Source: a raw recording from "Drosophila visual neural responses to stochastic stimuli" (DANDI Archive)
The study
The authors image neurons of the motion-detection circuit in the optic lobe of living fruit flies viewing visual stimuli. They alter ion channel expression in single cell types to ask how the timing of excitatory and inhibitory inputs affects the speed tuning of motion detection.

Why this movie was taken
It is one of many recordings collected to measure neural responses, here from a female control fly with no manipulation listed. Tm3 neurons, excitatory medulla inputs to the direction-selective T4 cells, express GCaMP6f (brighter when calcium rises). There is one two-photon fluorescence panel (930 nm excitation). The clip is an excerpt, raw frames 1425-2204 of 11369, with 4 averaged per movie frame: about 0.31 s per frame, 0 to 59.69 s, using the stated 13 Hz rate (a header saying 3 Hz is taken as an error). Averaging can hide fast changes. Stored frames appear already motion-corrected, so black margins or jumps may occur; bleaching is uncorrected. Smoothing is 1 px, contrast fixed, enlargement 2x. Scale is unrecorded and the view may be rotated or mirrored. The stimulus and its timing during this clip are not stored; horizontal stripes or uniform background flicker are probably stray stimulus light. No structures are labelled.

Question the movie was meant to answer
Does calcium-dependent fluorescence in Tm3 neurons change during a visual-stimulus session, and if so where and when?

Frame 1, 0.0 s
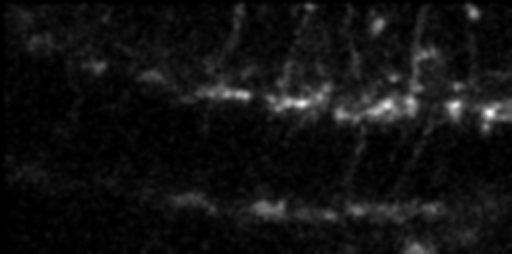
Tm3 neurons carry brightness increments (the ON signal) down through the columns of the medulla. Earlier work shows that their dendrites collect input from lamina neurons, chiefly L1, in the outer medulla, and that their cholinergic terminals excite T4 dendrites in layer M10. T4 compares this excitation with other excitatory and inhibitory inputs offset in time and space, so the speed of the Tm3 response should help set which motion speeds T4 prefers. This control fly keeps its normal ion channels and provides the reference timing for the study's manipulations.

In this plane, Tm3 neurites enter as thin, roughly parallel fibres, spread into a bright, beaded layer of arbors, then continue as faint fibres to a second, dimmer layer. The upper layer is probably the M5 arbors and the lower one the M9/M10 terminals, although nothing is labelled and the orientation is unknown.

GCaMP6f is already visible throughout these processes, brightest in patches of the upper layer. A single frame cannot separate high calcium from more indicator, denser membrane or better focus, so these patches need not be the most active. This frame serves as a starting level, not necessarily rest, because the stimulus at this moment is unknown.

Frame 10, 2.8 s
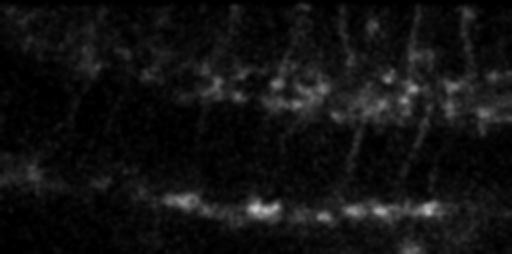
Tm3 terminals in the probable M9/M10 layer brighten by about 40% while keeping their bouton pattern, as a calcium rise would make them do. At 2.2 s the terminals, incoming fibres and boutons at the fibre feet all gain while the upper band still holds its form. That single step is only suggestive, because weaker flicker appears at 0.6 s.

The upper layer then behaves differently. Its solid band is steady to 2.2 s and loses about half its signal by 2.8 s, giving way to looser puncta and other stretches of connecting neurite. A uniform calcium change would not swap those structures, so the tissue has probably also moved in depth, which motion correction within the plane cannot undo. Unequal calcium in neighbouring branches could contribute.

Both layers are cut nearly edge-on, so a large depth shift should also have replaced the terminals, and it has not. A calcium rise there, where Tm3 contacts T4, is therefore the better reading of the terminal change, with movement added in the upper layer.

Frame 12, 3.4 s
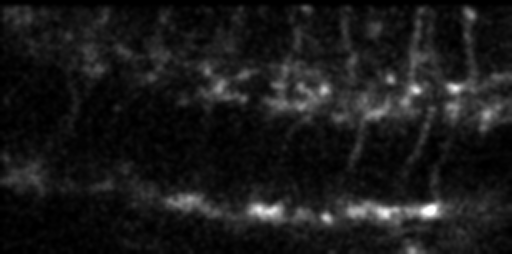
Tm3 terminals along the whole probable M9/M10 row brighten further, as a calcium rise shared by many cells would produce. Between 2.8 and 3.4 s the mean terminal signal grows by about 40%. The gain is graded, from little more than 10% at one end to about 65% in the endmost terminal at the other. Neighbouring columns view neighbouring points in space, so a stimulus could drive some Tm3 cells harder or sooner, and the rise should promote acetylcholine release onto T4.

The feet of the incoming fibres, the fibres themselves and the connecting neurites gain over the same steps, which suggests that calcium is rising through whole Tm3 cells. The terminals keep their places, so this is not a new row coming into view.

Movement in depth probably still adds to the picture: the upper puncta rearrange, one connecting neurite shortens and another can now be followed to the endmost terminal.

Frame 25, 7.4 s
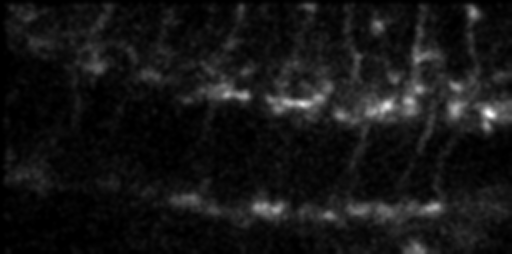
Tm3 calcium probably stays high for about 4 s and then falls. The terminals do not merely hold: from 3.4 to 6.8 s they gain about another 20%, and the connecting neurites gain nearly half, before both drop abruptly from 6.8 to 7.4 s. The terminal signal declines with a time constant near 0.5 s, a plausible speed for calcium clearance read through GCaMP6f, and the boutons keep their pattern as they dim.

The upper layer changes form over the same half second: the puncta at the feet of the incoming fibres fade while the solid band of arbors seen at the start returns. That exchange suggests a depth shift back toward the original plane, though arbors that share little of the response would also stand out once their neighbours dim.

A sustained rise need not conflict with a fast ON cell. Continuing flicker could keep driving it, and Mi1, a neighbouring ON input to T4, holds a plateau during a light flash (PMC13211874). In another control fly from this study, Tm3 terminals gain and lose a similar signal while their arbors stay nearly unchanged.

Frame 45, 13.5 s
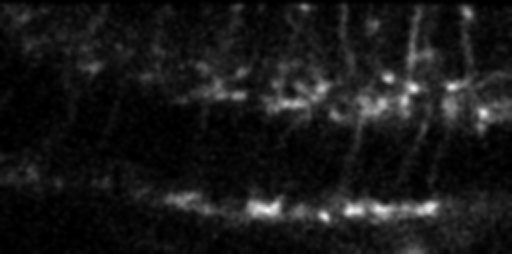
Tm3 terminals switch on a second time, starting between 12.0 and 12.3 s, about 9.5 s after the first rise. Before that, a small remainder of the earlier response fades: after the abrupt fall the terminals and neurites decline more gradually until about 10.5 s, then stay low to 11.7 s while the solid upper band persists. From 12.0 to 13.5 s the terminals roughly double in place along the row, and the incoming fibres and their foot puncta brighten too, as an ON-responsive cell would if its stimulus were repeated.

The upper band again weakens and its puncta reappear, most strongly at 12.6 s, so a depth shift of the tissue probably accompanies the response. From 12.6 to 13.5 s the upper boutons partly recover while the terminals stay bright. A calcium rise reaching the arbors would do this, and so would a plane that catches both sets of structures.

The terminals' fixed bouton pattern makes calcium the simpler account of their brightening. Movement is needed mainly for the upper exchange.

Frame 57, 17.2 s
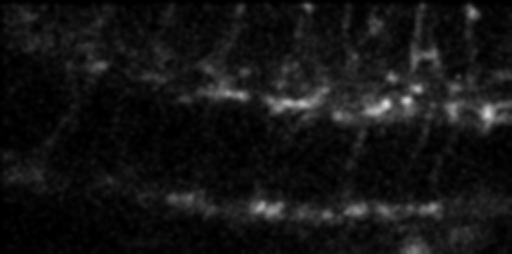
Tm3 terminals keep their raised calcium signal until about 16.6 s and then lose it quickly. They first gain slightly, fluctuate around a plateau with peaks near 14.5 and 15.7 s, and by 17.2 s have dropped to about half, still in place. The fall is about as fast as the one at 7 s, and the incoming fibres, foot puncta and connecting neurites fall with it, as expected when the drive to whole cells ends.

The upper band sharpens over the same steps, and a short bridge between two incoming fibres stands out. A calcium fall alone would not make those structures brighter, so a depth shift probably accompanies the end of the response.

The two bright phases last 4.5 to 5 s and begin about 9.5 s apart. Fluctuation within the plateau could be Tm3 following a changing stimulus, or small shifts of the plane, since upper structures waver too.

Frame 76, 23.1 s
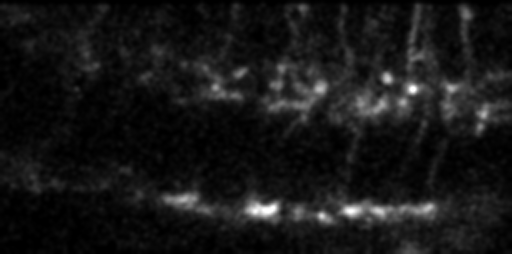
Tm3 terminals finish their fall by about 17.8 s, rest near a low level for four seconds, and then begin a third response at 22.2 s, again about 10 s after the last. The rise comes in two steps. At 22.2 to 22.5 s the terminals, connecting neurites and foot puncta brighten by roughly 40% from 21.8 s while the upper band keeps most of its pattern. By 23.1 s the terminals have more than doubled and the upper band breaks up.

The first step is the kind of change expected if calcium rises in whole Tm3 cells before the tissue shifts visibly, although a small depth change could look similar.

The cause of the pacing is now clearer. Two other control flies from this study also brighten on a 10 s cycle, and at nearly the same phase counted from the start of each recording. A shared experimental stimulus explains that agreement. Spontaneous muscle rhythm would not keep time across flies.

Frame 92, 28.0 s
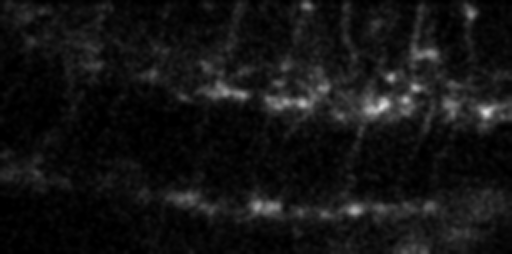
Tm3 terminals hold their third response for about 5 s and lose it between 27.1 and 28.0 s. The fall has a time constant near 0.5 s and is shared by foot puncta, incoming fibres and connecting neurites, which fits calcium clearing from whole cells when stimulation ends. Meanwhile the upper band sharpens and the bridge between incoming fibres reappears, so a depth shift probably accompanies the fall, as before.

Within the bright phase, the Tm3 signal fluctuates. Terminals dip by about a third at 25.5 s, when the upper pattern also turns partly back toward its resting form, so a brief movement is likely to contribute. At 27.1 s the terminals, foot puncta, fibres and neurites brighten together within a single step, ending about 10% above their level at 24.9 s. Whole-cell calcium could do this, but the upper band brightens as well and the peak is only one averaged frame long.

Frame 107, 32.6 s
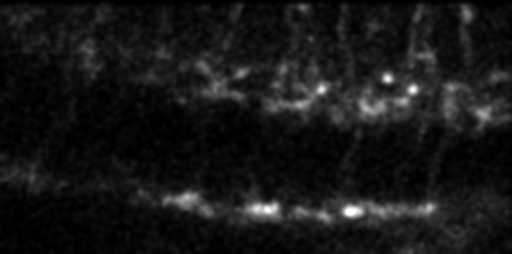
Tm3 terminals respond a fourth time, about 10 s after the third onset, as a repeating stimulus would make them do. The rise is fast: terminals are faint at 32.0 s, twice as bright at 32.3 s and nearly three times as bright at 32.6 s, with every bouton keeping its place. Foot puncta, incoming fibres and connecting neurites rise with them. The upper band had already dimmed slightly at 32.0 s and now dims and reshapes, so movement in depth probably comes with the response. No separate calcium lead can be resolved this time.

Before the switch, most of the previous response was gone by about 28.3 s. From there to 32.0 s the terminals drift down only slightly, while the upper band and bridge keep their pattern. That low level is close to a resting level for this stimulus, not a prolonged decay of calcium.

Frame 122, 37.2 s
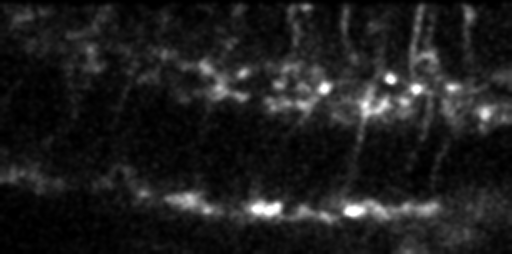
Tm3 terminals stay at two and a half to three times their resting signal throughout the fourth response, creeping upward by about a quarter from 32.6 to 35.7 s. Their bouton pattern does not change, so this is a sustained calcium signal in the same terminals, probably maintained by ongoing stimulation.

The upper layer is less stable. One arbor changes from a cup at 32.6 s to a fork by about 35 s, and the neurite below it, faint at first, can then be followed almost to the terminals. Calcium could brighten that neurite and pick out some branches, but slow creep or tilt of the tissue probably also contributes.

Fluorescence dips across upper boutons and, more weakly, terminals at 34.2 s and is back by 34.5 s. At 37.2 s the foot puncta and upper arbors brighten together in one step, whereas the terminals only regain their level of 36.6 s. This is too brief and too uneven to read as a separate response.

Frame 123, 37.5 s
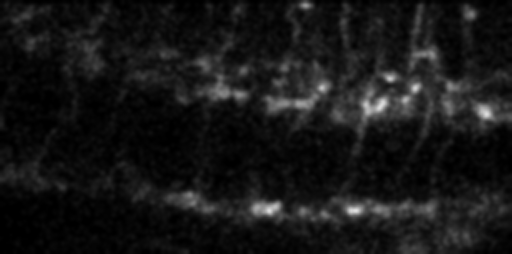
Tm3 terminals begin to lose their fourth response within a single 0.3 s step, dimming by almost 40% while keeping their places. The foot puncta and incoming fibres fall with them. Such a fall across compartments fits calcium clearing after the stimulus ends, about 10 s after the previous offset.

The upper band barely changes in brightness, so it stands out as a continuous line once its bright neighbours fade. The bridge between two incoming fibres also flattens and becomes clearer, and the connecting neurite beside it can be followed farther down. Those details are not explained by a uniform calcium fall, and a small shift of the plane probably comes with it.

The separation of the layers therefore has two likely parts: Tm3 terminals and fibre feet losing calcium, and tissue movement changing which upper arbors are sampled.

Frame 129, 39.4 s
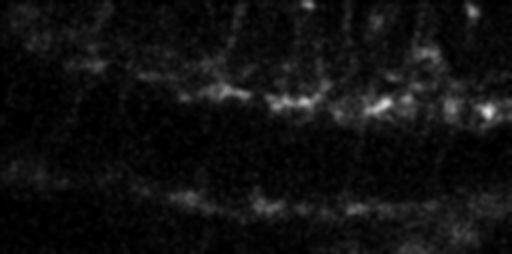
Tm3 terminals complete their fall, with most of the remaining loss over by about 38.2 s. Terminal signal decays with a time constant of about half a second and then wavers near rest, with one terminal briefly brighter at 39.1 s. This is a believable speed for calcium clearance reported by GCaMP6f, and the boutons dim without moving.

The connecting neurites also fade almost out of view, as they would if calcium fell through the whole cell. The upper band stays within about 10% of its level throughout, so this part of the arbor either takes little part in the response or is kept bright by a shift of the plane.

The forked upper arbor narrows to a single oblique streak. Unequal fading of its branches could do some of that, but a change of outline points to slight drift or tilt as well. The steady upper band also rules out bleaching as the cause of the terminal fall.

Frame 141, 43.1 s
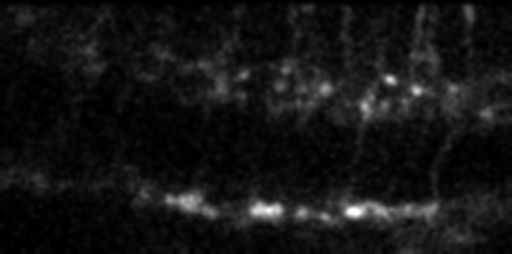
Tm3 terminals respond a fifth time, with onset near 42.2 s, again about 10 s after the last. From 39.4 to 41.8 s they rest: terminals stay faint and the upper band keeps its pattern with only mild flicker. Terminals and foot puncta then climb together, gaining about a third by 42.2 s, nearly doubling by 42.5 s and reaching about two and a half times rest by 43.1 s, with each terminal brightening in place.

The upper band falls to half over the same second. At 42.5 s both sets of structures are visible. By 43.1 s the oblique streak has become the forked arbor with its neurite below, and another neurite can be followed to the endmost terminal. That mixture would be expected while the plane moves, or while calcium rises in some branches before others.

The active and quiet states each last about 5 s, which suits a timed stimulus. The terminals probably report the response, while movement reshapes the upper layer.

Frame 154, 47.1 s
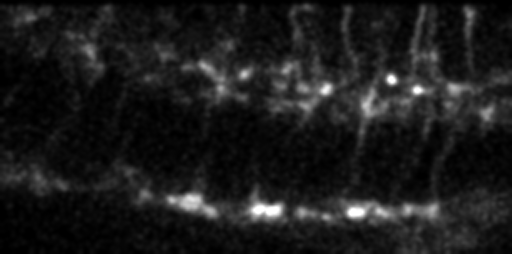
Tm3 terminals sustain their fifth response at about two and a half times rest, again with an unchanged bouton pattern. An ongoing stimulus would account for calcium that stays high for this long. Slower creep or tilt of the tissue probably continues in the upper layer: the neurite below the forked arbor becomes easier to follow by about 45 s, and a second one beside it comes into view.

Fluorescence dips at 46.5 s in terminals, foot puncta and many upper boutons, then recovers by 47.1 s, ending about 10% above its level at 45.8 s. The structures change little and the space between layers stays dark, so stray light is unlikely.

A joint peak also came at the end of the third response, at 27.1 s. A stimulus feature near the end of each presentation could evoke calcium in whole cells, but this one is mostly recovery from a dip, and fluctuations of this size also occur earlier in the plateau.

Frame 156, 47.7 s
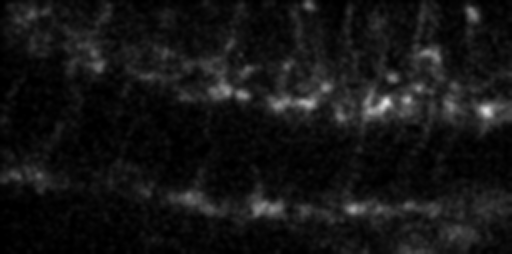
Tm3 terminals begin to lose their fifth response about 10 s after the fourth offset, falling by more than half in two steps between 47.1 and 47.7 s. They dim in place, and the puncta at the fibre feet fade mainly in the second step. Fibres and connecting neurites fade as well, including the one reaching the endmost terminal. Calcium clearing from whole cells at the end of stimulation fits both the speed and the spread of this fall.

The deeper edge of the upper layer brightens by nearly half as the terminals lose signal, the forked arbor reshapes into a cup, and the bridge between two incoming fibres emerges. A shared calcium fall cannot make these structures brighter, so movement in depth probably accompanies it. At 47.4 s both sets of structures are partly visible, as an intermediate plane or a mixture averaged across the change would show.

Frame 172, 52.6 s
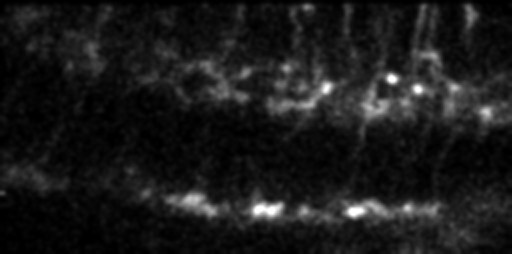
Tm3 terminals respond a sixth time, again about 10 s after the last onset. After the previous response they had reached their low level by about 48.0 s and only flickered there through 51.7 s while the upper band kept its pattern.

The new rise starts at 52.0 s, when the terminals are already about 45% brighter but the upper band has hardly changed. This is a modest sign that calcium leads the visible movement, limited by the 0.3 s averaging. By 52.6 s the terminals are more than two and a half times their resting level, each in place, together with three foot puncta, the incoming fibres and the neurite below the forked arbor. A calcium rise through whole Tm3 cells is the simplest account of that shared brightening.

Part of the upper band dims at 52.3 s and opens into a loop. Unequal brightening of neighbouring branches could change an arbor's apparent shape, but movement in depth probably contributes too.

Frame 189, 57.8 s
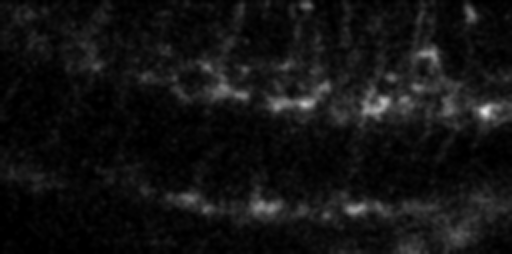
Tm3 terminals hold their sixth response for about 5 s and lose it between 57.2 and 57.8 s, as a repeating 10 s stimulus would time them. By 57.8 s the terminals have dimmed by more than half in place and the foot puncta have nearly vanished, while the bridge between fibres stays bright. The fast shared loss fits calcium falling in whole cells. The persistence of the bridge and deeper upper band shows either that those parts barely respond or that the plane shifts at the same time.

During the hold, the signal dips across terminals, foot puncta and upper arbors at 52.9 s and recovers by 53.2 s. A weaker dip at 54.5 s is mainly in the upper layer. The neurite below the forked arbor becomes traceable to the terminals, while an oblique one beside it, clearest at 53.5 s, fades, so slow creep or tilt probably continues.

Just before the fall, at 57.2 s, terminals, feet, fibres and upper band all brighten together for one frame. A similar peak preceded several earlier falls, so a response late in each stimulus is possible, but movement toward better focus would also brighten every compartment.

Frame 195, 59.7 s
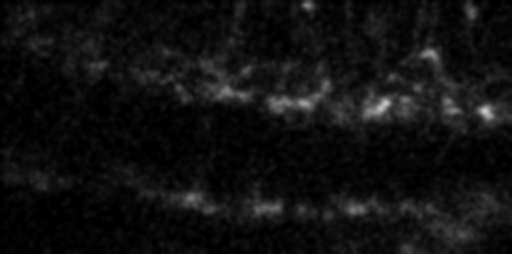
Tm3 terminals settle back to rest for a sixth time, dimming in place until about 58.5 s and then only flickering. The neurite below the cup, still traceable at 58.2 s, is almost lost by 58.8 s as the cup narrows to the oblique streak. The falling signal in terminals and neurite fits calcium clearing after the response, and the change of outline suggests slight residual drift or tilt. The upper band wavers by only a few percent and gains slightly by 59.7 s without the terminals.

Over the minute, Tm3 fluorescence changes strongly and repeatedly, most clearly in the deep terminals, which reach two and a half to three times rest on a 10 s cycle. Because the boutons keep their pattern at each switch and other control flies share the cycle, stimulus-driven calcium is the best explanation of the terminal signal. Movement probably explains much of the exchange in the upper layer. Separating the two exactly would need the stimulus record and a calcium-insensitive marker in the same cells.

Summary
Tm3 neurons carry ON signals through the medulla and probably release acetylcholine onto T4 dendrites in layer M10 (PMC5435463). The frames show incoming fibres, an upper arbor layer (probably M5) and deeper terminals (probably M9/M10).

The cells alternated between two states, each lasting roughly 5 s. In the active one, the terminals rose to about two and a half to three times rest, and fibres, fibre feet and connecting neurites brightened too. Rises came near 2.8, 12.3, 22.6, 32.4, 42.6 and 52.1 s, and falls near 7.2, 17.0, 27.6, 37.5, 47.5 and 57.6 s. The falls had time constants near 0.5 s.

The terminals kept their bouton pattern at each switch, which favours a calcium response. Upper arbors also exchanged, with a deeper band weakening by about a third, so the tissue probably moved as well. Slower drift changed the view across the minute.

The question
Yes, most probably. Tm3 fluorescence changes, most clearly in the deep terminals: faint at 0.0 s, bright at 13.5, 37.2 and 47.1 s, and dim again at 59.7 s. Six repeats make random noise and bleaching poor explanations, and terminals brightening as a nearly scaled copy of their resting pattern makes depth movement alone unlikely. Two other control flies share the 10 s cycle at nearly the same phase from the recording start, and one gains a similar terminal signal with nearly stable arbors, so the timing probably comes from the stimulus.

The exact share of calcium in the upper layer is unresolved, because a forked arbor and its neurite, clear at 37.2 and 47.1 s, are replaced by a narrow streak by 59.7 s. Nor can the movie say which stimulus, whose record is missing, evoked the change.

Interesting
1. Tm3 stays active for about 5 s. The stimulus may be a stretch of flicker alternating with a blank screen, repeatedly driving a fast ON cell; a plateau to steady light is the alternative. Confidence in stimulus locking is fairly high, and in the stimulus type low. Align the signal to the stimulus record without averaging frames.

2. The terminals gain two and a half to three times, while the upper layer as a whole gains about a third and its deeper edge weakens. In another control fly the terminals gain nearly threefold and the deeper edge of the upper layer only about one and a half times. Calcium may therefore rise more in the compartment that drives T4. Confidence is low to moderate, because movement could exaggerate the contrast. Image both layers as a volume with a red marker.

3. The endmost terminal is about half as bright in the last response as in the first, but its resting signal falls in the same proportion, so its relative response is unchanged. Drift or bleaching is more likely than adaptation of that Tm3 cell. Confidence is moderate. Repeat identical stimuli with depth tracking.

